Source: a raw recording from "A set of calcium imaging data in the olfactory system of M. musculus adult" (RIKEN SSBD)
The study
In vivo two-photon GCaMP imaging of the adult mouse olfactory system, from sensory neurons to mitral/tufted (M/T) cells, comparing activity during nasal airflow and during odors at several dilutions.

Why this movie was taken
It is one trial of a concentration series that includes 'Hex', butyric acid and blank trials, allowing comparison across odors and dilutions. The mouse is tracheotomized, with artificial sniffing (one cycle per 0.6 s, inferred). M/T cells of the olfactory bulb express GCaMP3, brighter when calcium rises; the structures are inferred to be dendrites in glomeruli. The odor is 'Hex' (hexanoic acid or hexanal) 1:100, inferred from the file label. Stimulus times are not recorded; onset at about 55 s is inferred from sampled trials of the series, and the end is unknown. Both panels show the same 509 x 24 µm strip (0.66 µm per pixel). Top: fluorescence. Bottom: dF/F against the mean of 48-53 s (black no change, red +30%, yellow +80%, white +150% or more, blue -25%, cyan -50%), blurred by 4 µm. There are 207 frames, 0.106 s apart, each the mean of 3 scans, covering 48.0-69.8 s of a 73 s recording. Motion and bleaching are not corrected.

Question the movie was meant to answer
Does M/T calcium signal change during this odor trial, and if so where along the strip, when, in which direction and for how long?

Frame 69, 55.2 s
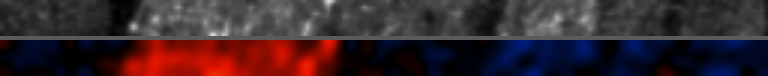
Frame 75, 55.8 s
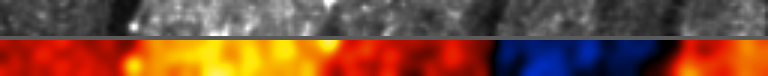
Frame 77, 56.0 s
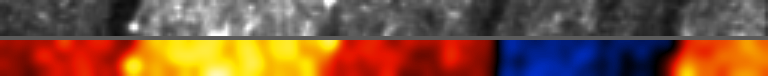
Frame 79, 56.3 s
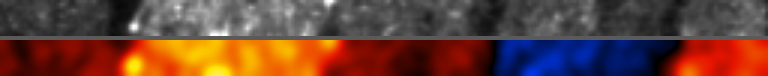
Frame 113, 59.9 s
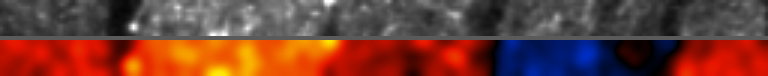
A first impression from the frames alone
The first glomerulus to turn on is also the first to turn off, so weaker glomeruli respond in a window shifted later by about a sniff or more. Seen: the strong glomerulus jumps at 55.2 s, while the others rise mainly on the second sniff (about 55.8 s). At the end it drops from a 75% crest at 61.4 s to about 30% on the next sniff and 7% by 62.3 s, while the others stay raised to about 62.4-62.9 s. Established: with one shared odor concentration, a higher-affinity glomerulus should turn on earlier and off later. Inference: the order here is not what affinity alone predicts. Either odor reaches and leaves different receptor zones at different times (air path, mucus sorption), or strong firing builds adaptation or inhibition that ends its response early. A pure delay predicts equal onset and offset shifts; adaptation predicts an offset lead that grows with concentration. The early collapse was also seen at 1:300.

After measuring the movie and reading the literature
First smell-unit on usually loses its drive first
In one mouse given one odor at three strengths, the patch of the smell centre that switched on first also had its strong response collapse first in all three recordings, about one to two sniffs before three other patches, although at the strongest dose it kept a weak response after the others had faded.

What counts against the claim comes first. At 1:100, the main movie, a low threshold (25% of plateau) reverses the offset order, because B keeps a weak raised response. And no mechanism could be tested: there is no odor trace, no sensory axon imaging, no repeat at one dilution.

The strip crosses several glomerulus-like stretches. With 'Hex' one of them, B, is excited most; the left end (A), adjoining stretch (C) and right end (F) less. At 1:100 B reaches 105% on the first odor sniff, the others 15-26%. At the end B adds no new crest on a sniff in which the others still crest at 66-121%.

At half-height B leads by 0.27-0.47 s at onset and 0.50-1.21 s at offset, in 9 of 9 stretch-by-trial comparisons over three dilutions. Across three thresholds onset order holds in 27 of 27 and offset order in 24 of 27, or 23 of 27 by first crossing; measured from each stretch's own late level it is 27 of 27. It survives correction for indicator decay and is absent in two of two controls. With Bua, A, C and F respond on the first sniff, so the lag belongs to the odor-glomerulus pair.

After its collapse B behaves differently in each trial: a trough and recovery above baseline at 1:300, a dip below baseline at 1:8100, only a decaying tail at 1:100. Two of three trials therefore suggest a cut-off beyond odor leaving; the blank has no such dip.

The reader's inference that affinity alone is insufficient is supported for the main drive, though B's long tail is what affinity predicts. A pure delay fails. A lead growing with concentration is not seen: A and C go the other way, F is roughly flat.

My preferred account is sensitivity for onset and history-dependent cut-off for offset (about 40%). The main rival is a second, stickier chemical driving A, C and F, the Bua-responsive stretches (about 30%). Release from inhibition is weak: 2 of 6 A/C comparisons, and F's rise also occurs in the blank.

The nearest paper opened, PMC8059884, already shows glomeruli with different onsets, durations and offsets to one odorant; decrement-sensitive cells are known (PMC6397952). What remains is the pairing of first-on with first collapse over three dilutions, in one strip of one mouse. The source paper could not be read. Purified odors, an odor sensor and axon imaging would separate the accounts.

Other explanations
1. Two chemical components (about 30%): B follows the fast main vapor; A, C and F follow a stickier component that arrives and clears later (acid impurity or oxidation product, line carry-over of butyric acid, or conversion in mucus). For: A, C and F are the 3 stretches driven strongly by Bua, and B is not; lags persist over 81-fold dilution; A and C rise 4-7% in the blank. Against: Bua itself starts on the first sniff in A, C and F; it does not by itself explain B's trough and recovery; odor identities are inferred from labels.

2. Release of A, C and F from inhibition by B (about 8%). For: A and C at 1:8100 jump by 19 and 17 points as B collapses (plateau sniff-to-sniff SD 5.7 and 5.6), not seen in the blank (-7, +2). Against: A and C at 1:100 and 1:300 change by only 4, -9, 5 and 1 (4 of 6 comparisons negative). F jumps 25, 17 and 8 points (SD 4.4, 6.9, 7.4), but also 12 (SD 4.3) in the blank, so much of it can be valve airflow.

3. Fixed delay from air path or receptor zone (about 7%). Against: unequal onset and offset lags; first-sniff responses of the same stretches to Bua. Odor-specific sorption delay is not excluded.

4. Affinity alone with one shared concentration (about 5%). Fits the onset and B's long tail at 1:100 and 1:300, but not the earlier collapse of B's main drive, clearest at 1:8100 where B falls below baseline while the others are still raised.

5. Indicator decay, amplitude scaling, motion or scattered light (about 5%). Against: own-plateau thresholds, deconvolution, steps at the borders, distant F behaving like A and C. About 5% left for causes not listed.

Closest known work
Nearest, PMC8059884 (opened in passages): glutamate input to mitral/tufted cells in mouse glomeruli. Same: glomeruli driven by one odorant differ in onset latency and duration; some return rapidly to baseline and others slowly after offset; patterns depend on the glomerulus-odor pair; suppression mostly mirrors the input. Left as new: the pairing of first-on with first collapse of the main drive, kept over three dilutions in one strip; not found in the passages read.
PMC6397952 (opened in passages): some mitral/tufted cells signal sniff-to-sniff concentration decrements, history-dependent adaptation proposed. Differs: single-cell spikes, not an offset order between glomeruli.
PMC4585128 (opened in passages): after 30 s of odor, glomerular responses are reduced for minutes, attributed to sensory neurons. Differs: much longer exposure and recovery.
PMC6826284 (opened in passages): electro-olfactogram maps do not follow odor sorption, counting against a simple sorption-zone account. Differs: epithelium, no offset order.
PMC6768483 (opened in passages): sensory neuron timing in dorsal and lateral bulb, and glomerular responses to pressure changes at the odor tube. Offset order not found in the passages read.
PMC10039900 (not opened, abstract only): nasal enzymes metabolise aldehyde odorants; plausibility of rival 1 only.
PMC6674558 (Spors et al. 2006, the cited receptor-input latency paper) is not in the open collection.

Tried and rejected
Pure delay (unequal lags). Adaptation lead that grows with concentration (reversed for A and C, roughly flat for F). Order independent of threshold (fails at 1:100, 25%). General disinhibition of neighbours (4 of 6 A/C comparisons negative, F confounded by the blank). Trough as a constant feature (absent at 1:100). Indicator decay (order survives deconvolution). Scattered light (steps at borders). Fixed glomerular or air-path latency (first-sniff Bua responses). Repeated frames (none).
Could processing have made it? There is no projection. Three-scan averaging (0.106 s) and the one-sniff smoothing used for half-times are identical for all stretches and shorter than the offset lags; the raw crests show the same order. Detector offset rescales amplitude, not own-plateau times. Display saturation (up to 14% of a column's rows) would hide B's fall, not hasten it. Uncorrected downward drift (late F -18, -10, -12%) makes F's offset look earlier, against the finding. The excerpt ends at 69.8 s and cuts off B's tail. F in the Bua trial, 134% to below baseline in about 1 s, is a separate case, not used.

